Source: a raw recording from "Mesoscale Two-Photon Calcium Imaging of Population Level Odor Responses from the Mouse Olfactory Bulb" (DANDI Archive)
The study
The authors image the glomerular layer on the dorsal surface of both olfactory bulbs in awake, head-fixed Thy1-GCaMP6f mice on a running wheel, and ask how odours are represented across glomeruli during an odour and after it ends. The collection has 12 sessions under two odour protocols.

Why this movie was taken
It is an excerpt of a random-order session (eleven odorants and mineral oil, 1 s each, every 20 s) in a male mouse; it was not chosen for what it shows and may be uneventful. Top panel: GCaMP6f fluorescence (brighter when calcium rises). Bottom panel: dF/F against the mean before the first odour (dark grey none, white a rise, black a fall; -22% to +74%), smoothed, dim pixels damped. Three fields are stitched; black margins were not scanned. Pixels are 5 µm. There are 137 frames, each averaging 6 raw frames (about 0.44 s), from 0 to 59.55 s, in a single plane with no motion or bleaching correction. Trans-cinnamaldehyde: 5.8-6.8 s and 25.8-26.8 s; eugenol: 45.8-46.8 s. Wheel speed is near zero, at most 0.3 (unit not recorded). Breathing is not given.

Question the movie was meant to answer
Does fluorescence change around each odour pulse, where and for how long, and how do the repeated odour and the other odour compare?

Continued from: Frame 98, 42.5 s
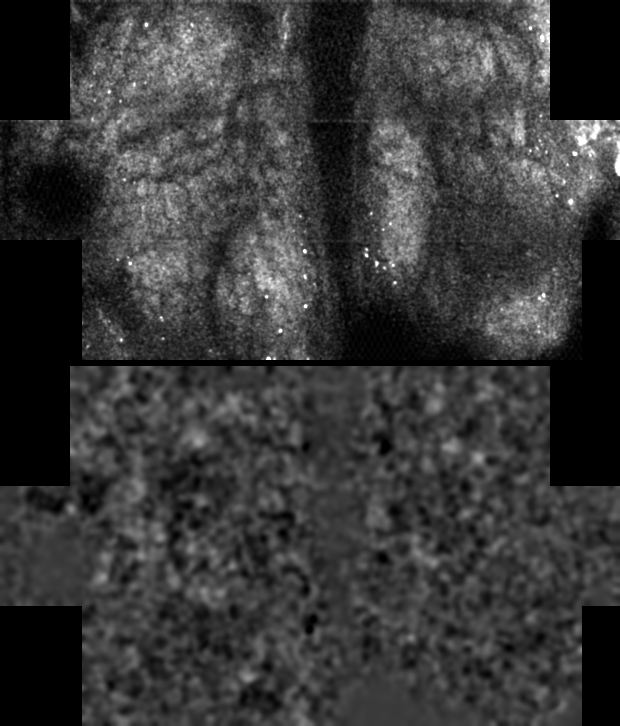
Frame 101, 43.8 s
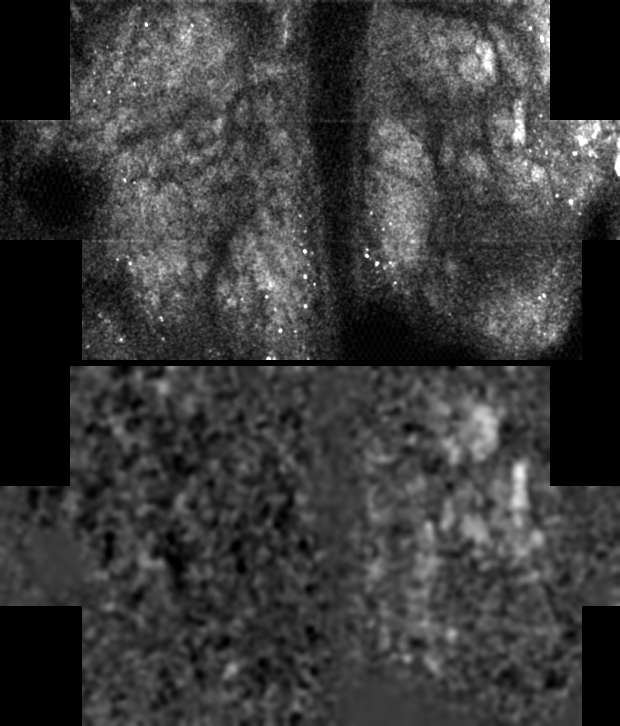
Mitral and tufted cells in the previously active bulb enter a fourth odour-free episode, about 2 s before eugenol. They are at rest at 43.3 s, with only a faint, fleeting patch in the end cluster at 42.9 s. Within one frame, GCaMP6f then rises in that cluster, the lateral streak and the units between, and more weakly along the edges of the medial tissue. The raw signal resolves rounded, glomerulus-sized units, so dendritic calcium is likely, although sharper vessels in both bulbs suggest that the focus shifted too.

The same glomeruli probably share a drive such as sniffing or arousal. Onset comes about 13 s after the last episode began, longer than the earlier 7-9 s gaps, which supports irregular timing. Anticipatory sniffing is possible, but episodes also began far from any pulse.

The opposite bulb shows no rise. The calm I hoped for has broken, and since earlier episodes lasted about 2-4.5 s, this one could overlap eugenol.

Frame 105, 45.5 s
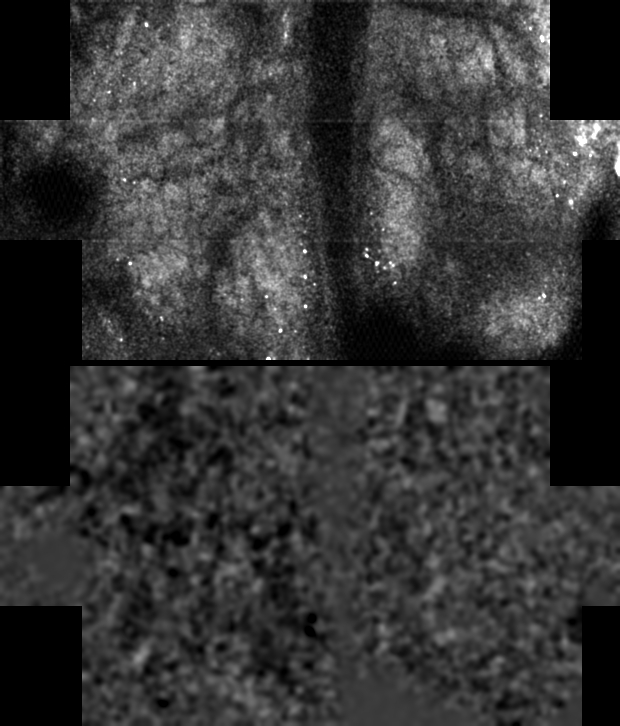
Mitral and tufted cells in the active bulb return to rest just before eugenol, after their shortest odour-free episode so far, about 1.5 s. Calcium falls from a single peak: by 44.2 s, GCaMP6f has largely dropped in the rounded units and along the medial tissue, while part of the end cluster and the lateral streak stay raised. Both are weak at 44.7 s, only traces remain at 45.1 s, and the bulb is near baseline by 45.5 s. One brief sniffing bout or arousal-linked input, followed by indicator decay and a little tapering drive, would explain this.

The overlap with eugenol I feared now looks less likely. The trough at 33.3 s came before another surge, but calcium then fell only to about half, whereas here it has returned fully to rest.

The opposite bulb shows no rise. It has darkened by about 3-4% since before this episode began, and the black spots at its medial edge lie on bright puncta, so a focus change is likelier than suppression.

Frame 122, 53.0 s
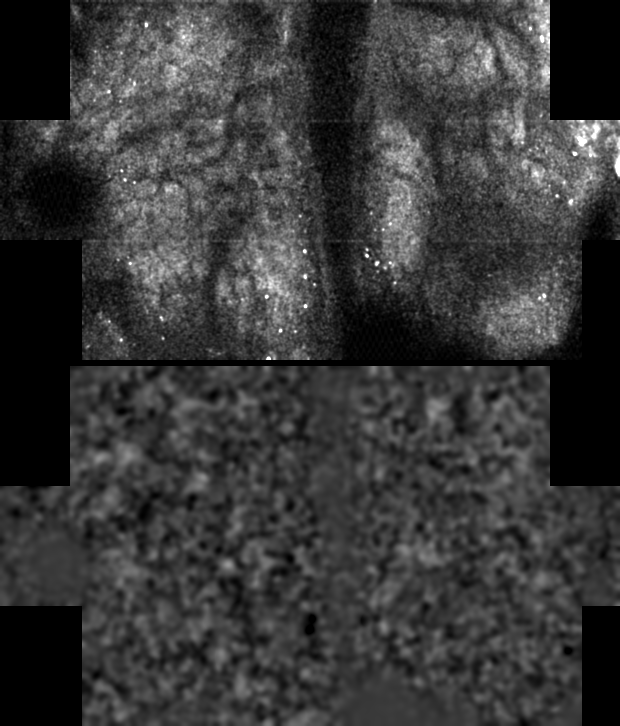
The same bulb's mitral and tufted cells fire again during the eugenol pulse, then return to rest quickly. From baseline at 46.0 s, GCaMP6f rises by 46.4 s, about 0.6 s after onset, first in a compact unit on the midline rim and a neighbour between rim and end cluster. Those two have risen by 30-40%, the lateral streak by only about 14%. At 46.9 s they remain brightest while compact units of the end cluster, other units between and the streak climb, and by 47.3 s the streak has caught up. By 48.2 s one end-cluster unit and a faint streak remain, and by 49.0 s the bulb is at baseline, where it essentially stays to 53.0 s.

The timing fits inhaled eugenol driving glutamate release, and the leading units differ from those of trans-cinnamaldehyde. In each odour-free episode so far, the streak exceeded this rim unit at the outset, so the early part is a candidate eugenol response. The later, weaker spread resembles those episodes, and sniffing triggered by the odour could add it. The rim unit also rose without the streak at 10.9 s, so one trial cannot establish a eugenol map.

The opposite bulb's diffuse darkening was present before eugenol and eases by about 49.5 s, so it is probably not odour-evoked suppression. Its bright spot at 50.4 s lies on a punctum and soon fades.

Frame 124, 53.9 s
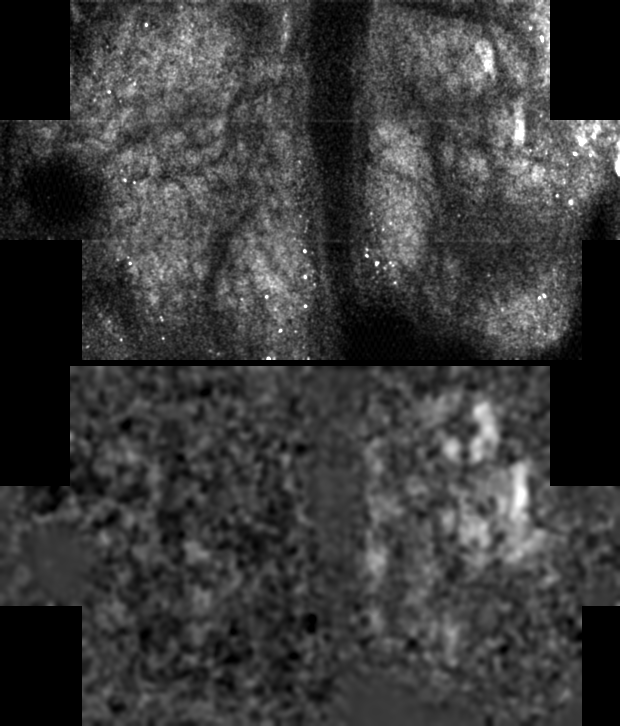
Mitral and tufted cells in the previously active bulb enter a fifth odour-free episode, about 7 s after eugenol ended. They are still at rest at 53.4 s, then within one frame GCaMP6f rises strongly in the end cluster and lateral streak, and more weakly in the rounded units between and along the midline rim. The end cluster and streak also brighten clearly in raw fluorescence, so dendritic calcium is likely. Such an abrupt, joint return after several quiet seconds again suits a shared drive, such as sniffing or arousal, better than lingering eugenol, though residual odour could add to it.

The streak leads and the midline-rim unit that led during eugenol is weak, the reverse of the order at 46.4 s. This supports treating the late, broad part of the eugenol-timed rise as shared activity and its first two units as the odour candidates.

The opposite bulb shows no rise. Its medial tissue dims by a few percent, as in earlier episodes, so either a focus change or weak suppression is possible; neither bulb shifts sideways by more than about 2 µm.

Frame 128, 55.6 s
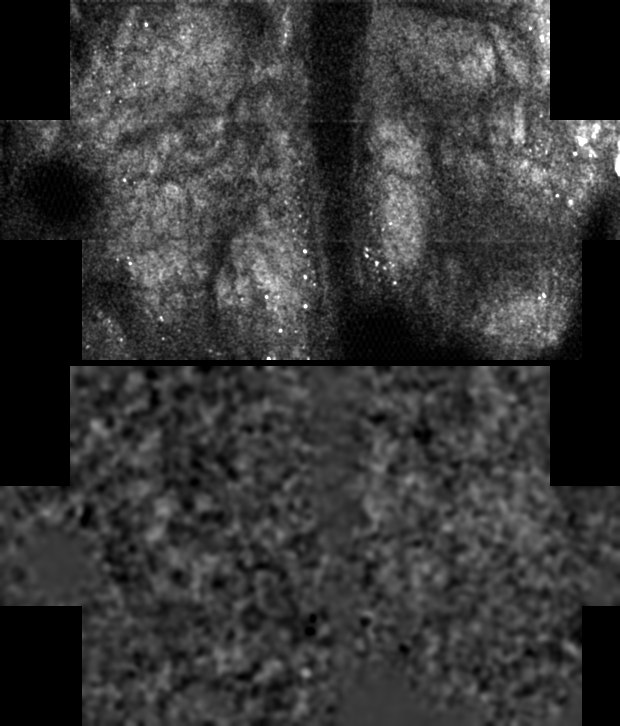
Mitral and tufted cells in the active bulb complete the fifth odour-free episode in about 2 s, and its parts peak in sequence. GCaMP6f in the end cluster and lateral streak is highest at 54.3 s. A compact unit on the midline rim peaks about one frame later, at 54.7 s, together with one rounded unit between rim and streak, when the cluster is already weakening. By 55.2 s the streak, end cluster and rim unit have all dropped to about 35-45% of their peaks, the small spot between rim and streak keeping rather more, and the bulb is near baseline by 55.6 s. Glomeruli probably share a brief drive such as sniffing, but differ in receptor latency or local inhibition.

The rim unit's delayed peak makes a movement origin unconvincing there, and neither bulb shifts sideways by more than about 2 µm, although tissue texture changes in both by 55.6 s, so focus may vary a little. The opposite bulb's medial darkening is strongest around 54.3 s, at about 7%, and eases as the episode ends, so weak suppression or a focus change remains possible.

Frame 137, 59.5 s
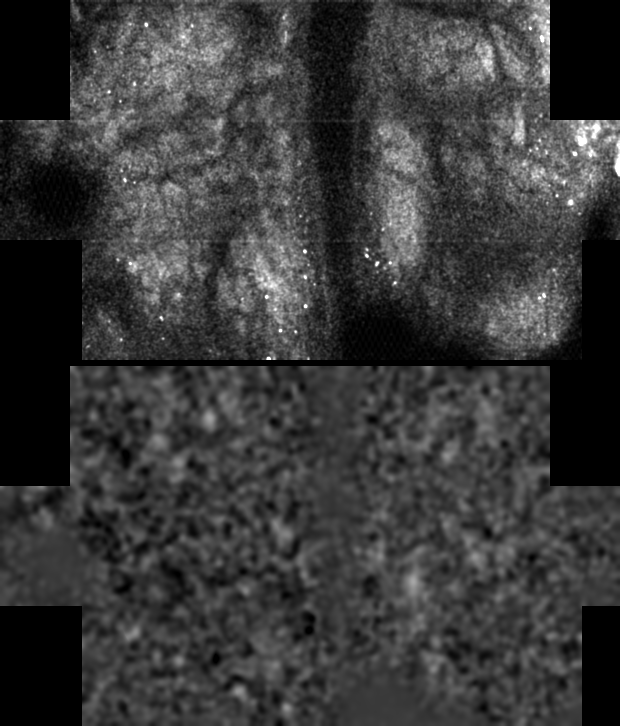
Mitral and tufted cells in both bulbs stay near rest for the last 4 s, so the fifth odour-free episode has ended without a further wave. The lateral streak and lateral end cluster dip shallowly below their pre-odour level around 57-58 s, as they did after earlier episodes, which fits a brief pause in cells that have just fired. The end cluster, streak and midline rim show no joint return. Isolated faint rises, such as those at 58.2 s and in the medial tissue at 59.5 s, are no larger than baseline flicker. The opposite bulb's medial darkening does not persist, and the black spots lie on bright puncta, so they probably reflect a focus change rather than suppression.

Over the minute, fluorescence in one bulb rose around all three pulses, but also in five episodes without odour. Two parts of the trans-cinnamaldehyde pattern repeat: one strong end-cluster unit and a medial-edge patch rise at both pulses, start within about half a second, are largely gone about 1 s after offset, and rise less in every odour-free episode. The wider activity at the first pulse cannot be separated from the recurring shared activity, probably sniffing or arousal. Eugenol begins in different units, on the midline rim and beside it, but that rests on one trial. Breathing records and more trials are needed.

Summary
Mitral and tufted cells receive glutamate from sensory axons in glomeruli, while local interneurons restrain them; GCaMP6f here mainly reports calcium in their dendritic tufts. Both bulbs start at rest. At the first trans-cinnamaldehyde pulse of the excerpt, calcium rises from 6.1 s in one bulb. A strong end-cluster unit more than doubles its fluorescence at 6.6 s and a medial-edge patch rises with it; both have largely dropped by 7.4 s. The lateral streak, midline rim and units between rise too, but stay up, dip and rebound (8.8-9.2 s), and fade by about 10-11 s. This second set becomes active without odour at about 14-16, 23-24.5, 30-35, 44-45 and 54-55 s. The longest episode peaks near 30.7, 32.4 and 33.7 s, so its drive was probably renewed. The repeat pulse meets a resting bulb and excites mainly the end cluster and the edge patch (26.3-28.0 s). Eugenol coincides with a rise that starts in a rim unit and its neighbour (46.4 s), broadens, and is gone by 49.0 s. The bulb is again near rest at 59.5 s. The opposite bulb never shows a sustained rise. Sniffing or arousal probably drives the shared episodes. The tissue shifts sideways by no more than about 2 µm, so such movement explains little; focus changes remain possible.

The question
Largely yes for trans-cinnamaldehyde, tentatively for eugenol. Fluorescence rises in one bulb around all three pulses. The same end-cluster unit and medial-edge patch respond to both trans-cinnamaldehyde pulses, starting within about 0.3-0.5 s and largely gone about 1 s after offset. The unit rises by over 140% at the first pulse and about 70% at the repeat, against about 20% or less in four odour-free episodes and about 50% at the peak of the longest. The wider, 3 s activity at the first pulse resembles the odour-free episodes and cannot be assigned to the odour. The smaller repeat does not establish adaptation: these were the 16th and 17th presentations, and breathing is unknown. Eugenol's rise begins in different units and fades within about 2 s of offset; its late, broad part resembles the odour-free activity, and there is only one trial. No secure odour-evoked suppression appears, although the streak and lateral end cluster dip about a tenth below their pre-odour level after several episodes.

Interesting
1. One bulb carries nearly all the activity, with or without odour, while the other dims by a few percent during many of the broad episodes. Its nostril may receive more airflow, or the other bulb may be imaged too deep or have weaker indicator expression; the dimming could be weak suppression, focus or a display offset. In other work, plugging one nostril lowers resting activity in the bulb on that side [PMC13116878]. The asymmetry is clear; its cause is unknown. Recording airflow in each nostril, closing each in turn and refocusing on the quiet bulb would test this.

2. The odour-free episodes recur irregularly in a largely fixed set of glomeruli while the wheel is nearly still, so running is an unlikely cause. In awake mice, sniff bursts raise mitral and tufted fluorescence even in clean air [PMC3610170]. In another mouse of this dataset, mineral oil gave no rise, yet similar odour-free episodes occurred, so they are not peculiar to this animal. I am fairly confident of neural activity, but not of its source. Faster imaging with breathing, pupil and motion records, then naris closure, would separate these.

3. Odour-linked and shared glomeruli lie side by side: the end cluster's strongest trans-cinnamaldehyde units are nearly silent while their lateral neighbour joins most odour-free episodes. Different receptors could explain this, and the dips after episodes suggest that the shared units are briefly inhibited or lose tonic drive. Confidence is moderate for trans-cinnamaldehyde and low for eugenol and the dips; repeated trials with glomerular traces and sniff timing would test it.

